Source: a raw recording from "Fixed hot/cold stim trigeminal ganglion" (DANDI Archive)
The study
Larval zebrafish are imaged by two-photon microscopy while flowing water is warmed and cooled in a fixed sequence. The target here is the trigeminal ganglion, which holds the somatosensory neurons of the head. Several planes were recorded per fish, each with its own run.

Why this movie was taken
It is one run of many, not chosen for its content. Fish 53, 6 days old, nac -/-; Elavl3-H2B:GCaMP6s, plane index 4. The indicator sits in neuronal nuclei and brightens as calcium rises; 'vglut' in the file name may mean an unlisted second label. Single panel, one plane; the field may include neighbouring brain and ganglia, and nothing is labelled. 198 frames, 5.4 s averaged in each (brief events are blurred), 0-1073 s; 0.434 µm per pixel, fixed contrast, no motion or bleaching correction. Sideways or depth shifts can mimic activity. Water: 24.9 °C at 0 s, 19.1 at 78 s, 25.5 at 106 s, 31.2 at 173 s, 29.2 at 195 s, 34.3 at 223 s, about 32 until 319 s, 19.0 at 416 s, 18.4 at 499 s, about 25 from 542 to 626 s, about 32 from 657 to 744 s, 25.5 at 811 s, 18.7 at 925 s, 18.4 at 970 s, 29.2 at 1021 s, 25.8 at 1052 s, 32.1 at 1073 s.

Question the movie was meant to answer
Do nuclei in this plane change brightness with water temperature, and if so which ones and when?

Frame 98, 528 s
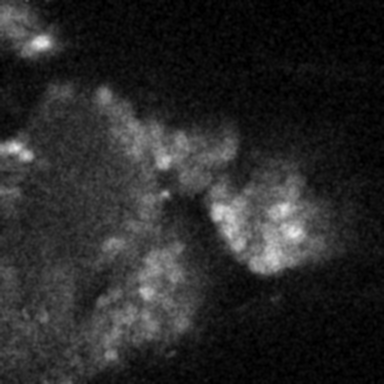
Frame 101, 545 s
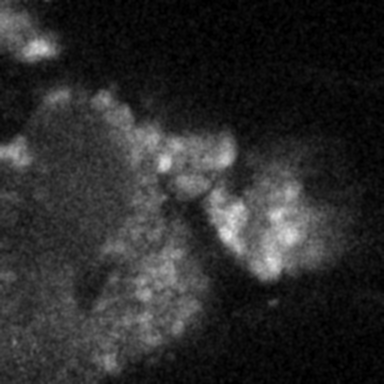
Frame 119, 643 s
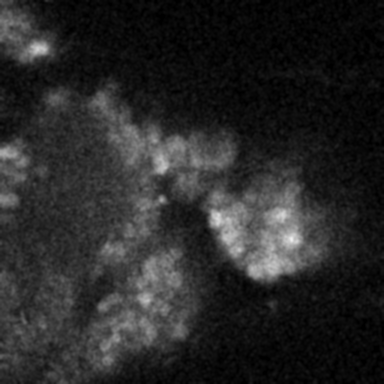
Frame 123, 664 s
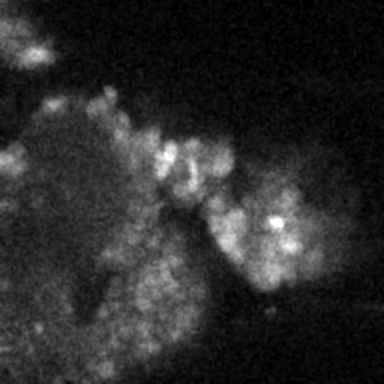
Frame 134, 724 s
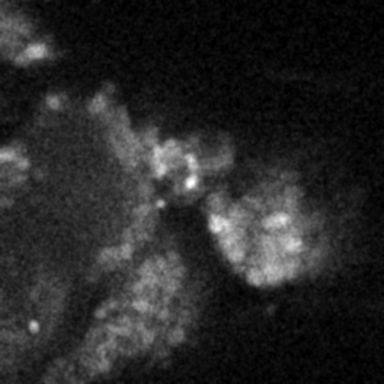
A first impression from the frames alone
A ganglion neuron fires in long, irregular bouts after cooling begins, once near 30 °C and otherwise near 18-20 °C. Seen: the nucleus is dark for most of the run, then bright at about 452-507 s, 763-773 s, 888-893 s and 916-959 s. The surrounding tissue barely moves at these onsets, and the notes find no dependence on depth at this site. The bouts differ in latency: over 30 s after water reaches 19 °C in one cycle, but within about 20 s of the start of cooling near 30 °C in another. No bout is visible in the first cooling. Known: cold-sensitive afferents in other vertebrates can fire in bursts and adapt. Inference: this may be a cooling-biased cell whose threshold shifts with recent warmth, a bursting cold fibre, or a spontaneously active cell of another modality that coincides with cooling. It is the clearest on/off event inside the ganglion.

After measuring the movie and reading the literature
One head sensory neuron fires in irregular bouts
One nerve cell in what looks like a baby zebrafish's head sensory ganglion switches on and off in irregular bouts, five of its six in cool or cooling water, but one cell in one run cannot show that cooling causes it.

Sensory neurons of the head sit in the trigeminal ganglion, and some report cooling. The first reader picked one nucleus at the narrow end of the presumed ganglion. The event is real, in 1 nucleus and 1 run: after registration it rises three to five times above background in five bouts starting at 452, 763, 888, 915 and 937 s. The tissue slides about 18 px with temperature, but the cell is both on and off at the same position and nothing moves before it switches on. All bouts peak at one site.

What they mean cannot be settled; the tests needed (many cooling steps, long constant temperature, touch and flow controls, one nucleus followed in depth) are not in the data.

Against a cooling code: one of three coolings has no bout. A weaker sixth event at the same site, missed by the first reader, comes at 267 s in nearly steady 32.3 °C water (5.7 SD). In the next plane of the same fish a spot about 2 µm away brightens at 234-267 s in 33.5-32.3 °C water, up to 10 SD where depth-matched frames reach 0.9 SD, though it may be a neighbour. Counting separate events, 4 of 5 fall in cool or falling water, which is 54% of the run (P = 0.26). Also, only 22 of 89 warm or steady frames lie at a depth where bouts were seen, against 51 of 68 cool frames, so silence in the warm is poorly sampled.

For a cooling code: shuffling whole bout trains gives P = 0.015 for low temperature while on, 0.051-0.066 for cool or falling water, and 0.045 within depth-matched frames, uncorrected and post hoc. And irregular response is no disproof. Of 18 other cool-weighted sites in these movies, 10 skip the first cooling, 3 respond in all three cycles and 4 start on the second cold plateau. I had first argued the opposite; the count went against me. The same count removes much of what looked unusual about this cell.

I lean slightly (45% to 42%) to an irregularly active neuron, spontaneous or driven by unrecorded touch or movement, over a variable cooling-biased afferent. Cause and modality are untested.

The processing could not have made the bouts: 5.4 s averaging and smoothing blur events but do not create a 20 SD change at one nucleus lasting up to 55 s, and the contrast is fixed. Averaging does hide firing pattern, so 'burst' here means a calcium bout, not spike bursts. A single plane does hide activity when the cell leaves focus.

Burst firing of cold endings in mouse and spontaneous activity of young mouse trigeminal neurons are known; what remains is one zebrafish example. No source paper was found.

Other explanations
1. Cooling-biased afferent with variable response from cycle to cycle (about 42%). For: the shuffles above; other cool-weighted sites are just as variable. Against: the 32.3 °C event and, if it is the same cell, the plane-5 warm bout. The plane-5 peak is (167,289) against (170,286), about 1.8 µm off, so it may be a neighbour below.
2. Movement- or touch-driven cell as a specific form of the lead. Not testable: no movement record. None of the other 23 traced sites in the plane follows it (correlation at most 0.24), which gives no support for a shared event.
3. Drift or depth change as the source of the bouts (below 2%). Rejected, though it limits what can be said about the warm phases.
4. Two overlapping nuclei: centre and right sub-regions rise together in the bouts; a dimmer neighbour at x about 277 joins weakly at 763 s. The 267 s event shows in the centre only, so a partly different cell is possible there (about 10%).

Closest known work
Nearest: PMC4591370 (passages opened). Mouse cold-sensitive endings burst more at lower steady temperature, respond to cooling and fall silent on warming. Same: firing in bursts in the cold. Differs: millisecond bursts with a dependable cooling response; here bouts of about 10-55 s, 1 of 3 coolings without any.
PMC9522796 (passages opened). Neonatal mouse trigeminal neurons show spontaneous calcium transients ex vivo at a stable 25 °C, mostly uncorrelated, fading by adulthood. Same: single young trigeminal neurons switching on without stimulus. Differs: mouse, ex vivo, no temperature change.
PMC13588332 (passages opened). Cold swab raises calcium in mouse dorsal root neurons. Differs: brief noxious cold.
PMC13121368 (passages opened). Zebrafish trigeminal region active with sound; no thermal test of the ganglion in the passages seen.
PMC5025543 and PMC5106201: search results only, not opened.
Left as new: only a single larval zebrafish example.

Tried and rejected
- Motion, saturation or duplicated frames as the cause: rejected.
- My own earlier argument that cooling cells respond to each ramp and this one does not: rejected by the count in a check (3 of 18 respond in all three cycles). That count uses a fixed threshold without depth correction, so some misses may be depth shifts, and sites in different planes may be the same cell.
- Plane-wide event: no other traced site follows the cell.
- Finding the cell in planes 1 and 2: the nucleus at plane 2 (172,294) fires at 76-82 s and 300 s, but depth and neighbours do not match.
- Plane 5 in the cold: depth index 30-35, which includes the value (33) at which the spot was visible at 267 s; no bout there, with low sensitivity.
- Plane 5 rises at 664-686 s (up to 5 SD) fall in a depth excursion and are not counted.

